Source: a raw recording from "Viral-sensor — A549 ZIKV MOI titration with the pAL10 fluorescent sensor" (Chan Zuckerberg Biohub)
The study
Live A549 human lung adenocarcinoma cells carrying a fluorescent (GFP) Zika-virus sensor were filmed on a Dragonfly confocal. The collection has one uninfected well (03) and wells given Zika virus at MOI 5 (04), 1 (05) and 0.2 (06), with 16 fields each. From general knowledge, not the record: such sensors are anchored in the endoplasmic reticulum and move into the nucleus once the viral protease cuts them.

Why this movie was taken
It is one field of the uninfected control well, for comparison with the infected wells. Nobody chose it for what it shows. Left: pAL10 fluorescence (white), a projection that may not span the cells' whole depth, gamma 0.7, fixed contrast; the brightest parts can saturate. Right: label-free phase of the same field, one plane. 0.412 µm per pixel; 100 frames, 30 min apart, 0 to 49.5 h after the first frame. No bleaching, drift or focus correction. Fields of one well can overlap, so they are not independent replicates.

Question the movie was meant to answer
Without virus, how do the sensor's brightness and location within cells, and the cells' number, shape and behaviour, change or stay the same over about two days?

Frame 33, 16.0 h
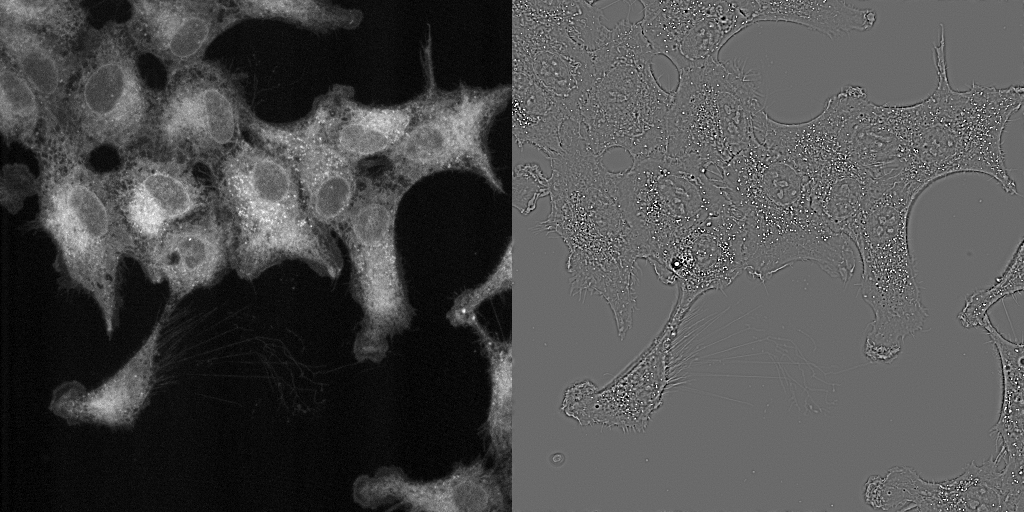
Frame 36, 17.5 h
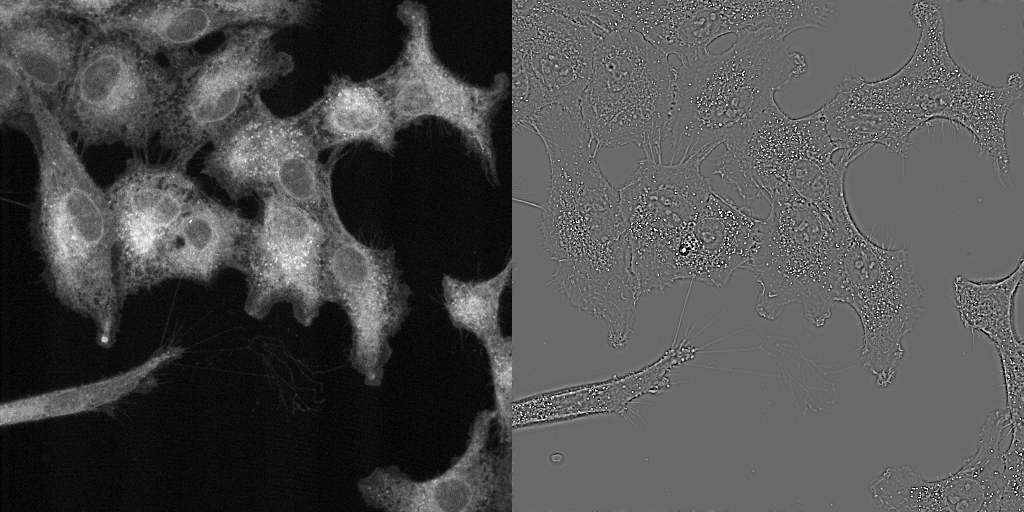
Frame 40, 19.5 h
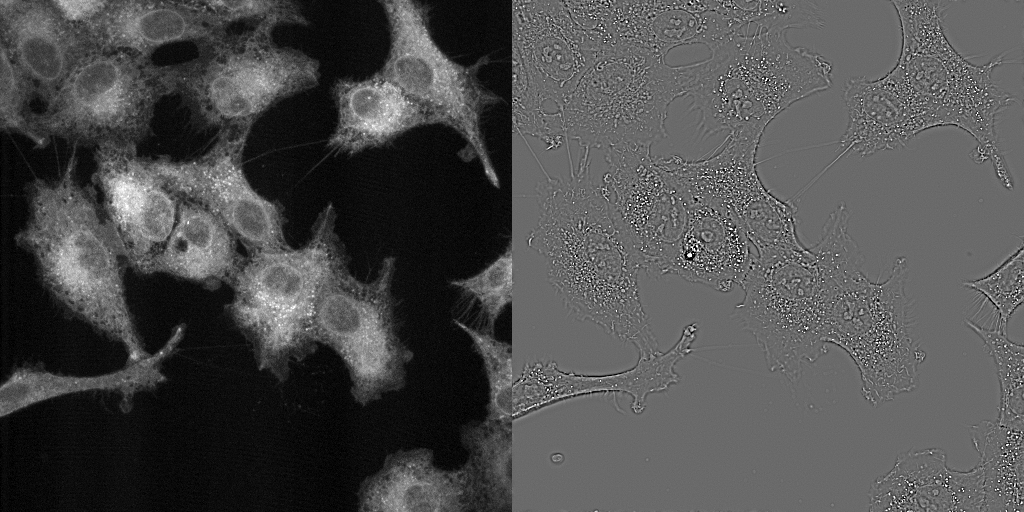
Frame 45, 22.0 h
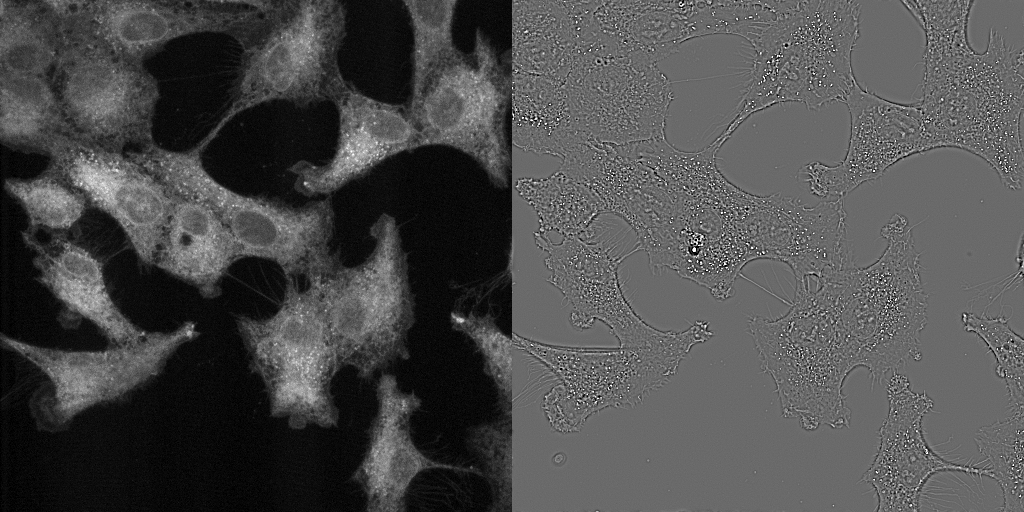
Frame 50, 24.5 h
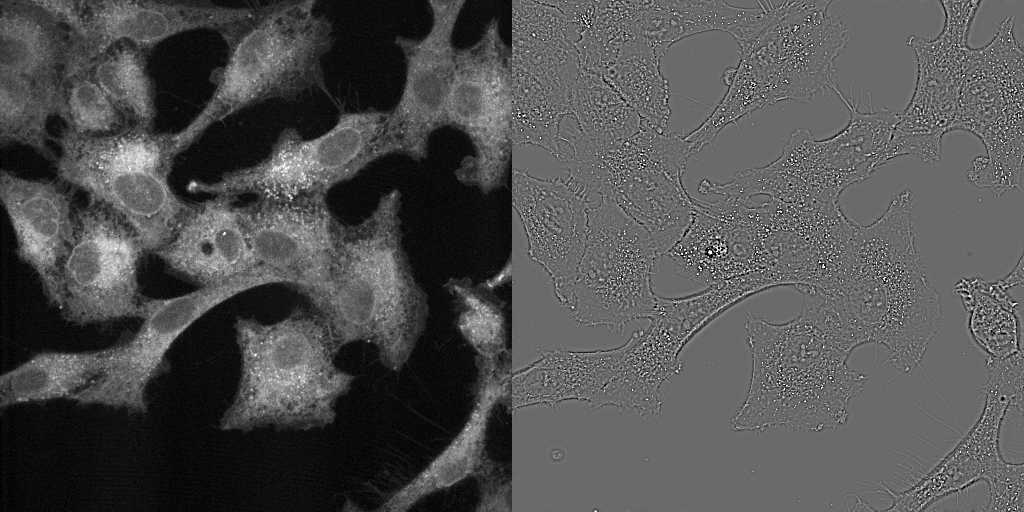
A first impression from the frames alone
A slow wave of small pAL10 spots rises and falls without virus. Seen: cells with a smooth ER meshwork in the first hours carry many small bright cytoplasmic pAL10 spots from about 14 h. The spots stay common to about 33 h, persist in a few cells to about 42 h, and are rare at 49.5 h while nuclear rims remain resolved. Neighbours in the same focal field differ strongly, so a field-wide optical change alone does not explain the pattern. Established: an ER membrane reporter can be delivered to lysosomes by ER turnover, can aggregate, or can concentrate in ER whorls. Inference: the culture passes through a transient state of ER or reporter turnover, perhaps tied to time after plating, medium ageing or density. The background predicts only an even ER pattern, and these spots could confuse texture-based infection scoring.

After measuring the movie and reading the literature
Sensor-bright specks build up in uninfected cells too
In Zika-sensor cells, with or without virus, small bright specks become several times denser during the first day or more of filming, a minority of them on tiny granules also visible without fluorescence, and in most fields they later thin out, partly because the cells cover more area.

What cannot be settled comes first. There is no lysosome marker, no sensor-free cell and no z-stack, so the identity and cause of these specks are untested. One test of whether they are sensor at all, a dependence on each region's sensor level, succeeded in one control field of five.

What is seen is firm. Uninfected A549 cells carrying pAL10 start with a smooth reticulum and slowly become speckled. Net specks rise from 3 to 15 per 1000 µm² by about 25 h and fall to 6.5. All seven movies measured show the rise: five control fields and two infected fields. The five controls share one well, so they count as one culture. Synthetic specks are recovered equally at all times, artificial dimming changes nothing, and blur strong enough to hide specks would remove texture that early frames keep. No control cell shows the nuclear sensor that marks infection; four automatic hits proved to be bright perinuclear reticulum.

The label-free channel gives a partial clue. By 25-40 h, 20-33% of specks lie on phase-bright granules, against 9-12% by chance, in the controls other than slower-rising other5 (13-23%); at 0 h the overlap is near chance. Granule density hardly changes until 35 h in the main field, while their sensor signal goes from none to a few per cent above surroundings. This suggests granules already there fill up, although none was followed individually. Most specks still match no granule, either because the phase image is one plane or because they are something else. The match also lags behind the early rise in number. In infected cells that have sent the sensor to the nucleus, specks persist in a dim cytoplasm, up to about 30 bright against 1.5 dark controls per 1000 µm², so they are not just dense reticulum.

Sensor collecting in lysosome-like granules is the best single account, at about 45%. Autofluorescent granules, lipid droplets or lamellar bodies, and ER-derived bodies all stay open.

The fall is weaker than the rise. Per whole field, main drops from 349 to 222, three other controls lose about 14-31%, and one is still rising at the end. Much of the fading is dilution as cells cover more ground, and thicker cells or slight softening may add. 'Rises, then thins in most fields' is safer than a wave.

The record has no paper. FlavER, the nearest opened work, imaged mock cells without mention of specks in the passages read. ER reporters reaching lysosomes, and tags persisting there, are known, though GFP is usually quenched. The practical lesson is that specks alone do not signal infection in this line.

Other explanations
1. Autofluorescent granules (lipofuscin or flavin, possibly light-induced): about 25%. For: granular, partly phase-bright, grow with time, persist in cleaved cells, little dependence on sensor level in 4 of 5 controls. Against: near-zero excess in the dimmest cells of other5. No sensor-free cells to decide.
2. Reporter on lipid droplets or lamellar bodies: about 15%. For: phase-bright, A549. Against: large vacuoles exclude the sensor; small droplets not excluded.
3. ER whorls, aggregates or ER-derived vesicles: about 12%. For: most spots do not match a granule. Against: persist after loss of the ER pool.
4. Focus, bleaching, detection or projection artefact causing the rise: under 3%. Minor contribution to the fall is possible.
5. Virus or leaked virus: not needed, 0 of 5 control fields with nuclear sensor.

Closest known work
Nearest: PMC9640912 (opened, passages): FlavER, an ER-anchored flavivirus protease reporter imaged every 20 min for 20 h, mock included. Same: sensor principle, live imaging. Differs: U2OS and DENV; the passages read give nuclear/ER ratio and ER intensity and no mock puncta. Left as new: only the measured time course of specks in an uninfected viral-sensor line.
PMC10136497 (opened, passages): ER-phagy reporters (ss-RFP-GFP-KDEL, SRAI) form lysosomal puncta, few in full medium, more in starvation. Differs: lysosome marker used, starvation imposed, and GFP is quenched in lysosomes there, which argues mildly against simple lysosomal GFP here.
PMC3931630 (opened, passages): fluorescent tags can be clipped and persist in lysosomes; cites Katayama 2008, 'GFP-like proteins stably accumulate in lysosomes' (title only seen). Differs: red tag on lysosomal proteins, no time course.
PMC11864615 and PMC9385206 (abstracts only): lysosomal delivery reporters; the latter says GFP is efficiently degraded in mammalian lysosomes.

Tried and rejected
Loss of sensitivity from bleaching: rejected by injected spots and dimming. Defocus as cause of early scarcity: rejected by blur test and odd/even comparison. Mesh texture as spots: controlled by dark minima. Virus-specific: rejected, rise in 5 of 5 controls with no nuclear-sensor cell. My earlier claim that sensor level drives spot brightness: withdrawn as general, consistent in 1 of 5 controls. My earlier wording that spots 'sit on' phase granules: narrowed to an above-chance minority. Could projection, averaging or excerpting cause it? The projection can hide or add depth and limits the phase match, and reduction in size blurs spots, but both are described as constant over time and recovery is flat, so they do not make the rise. Cells becoming thicker or denser could lower late contrast. The fixed display and gamma were inverted; saturation is at most 52 pixels in the eight main frames checked. Spots and granules were not tracked; 30 min was judged too long.

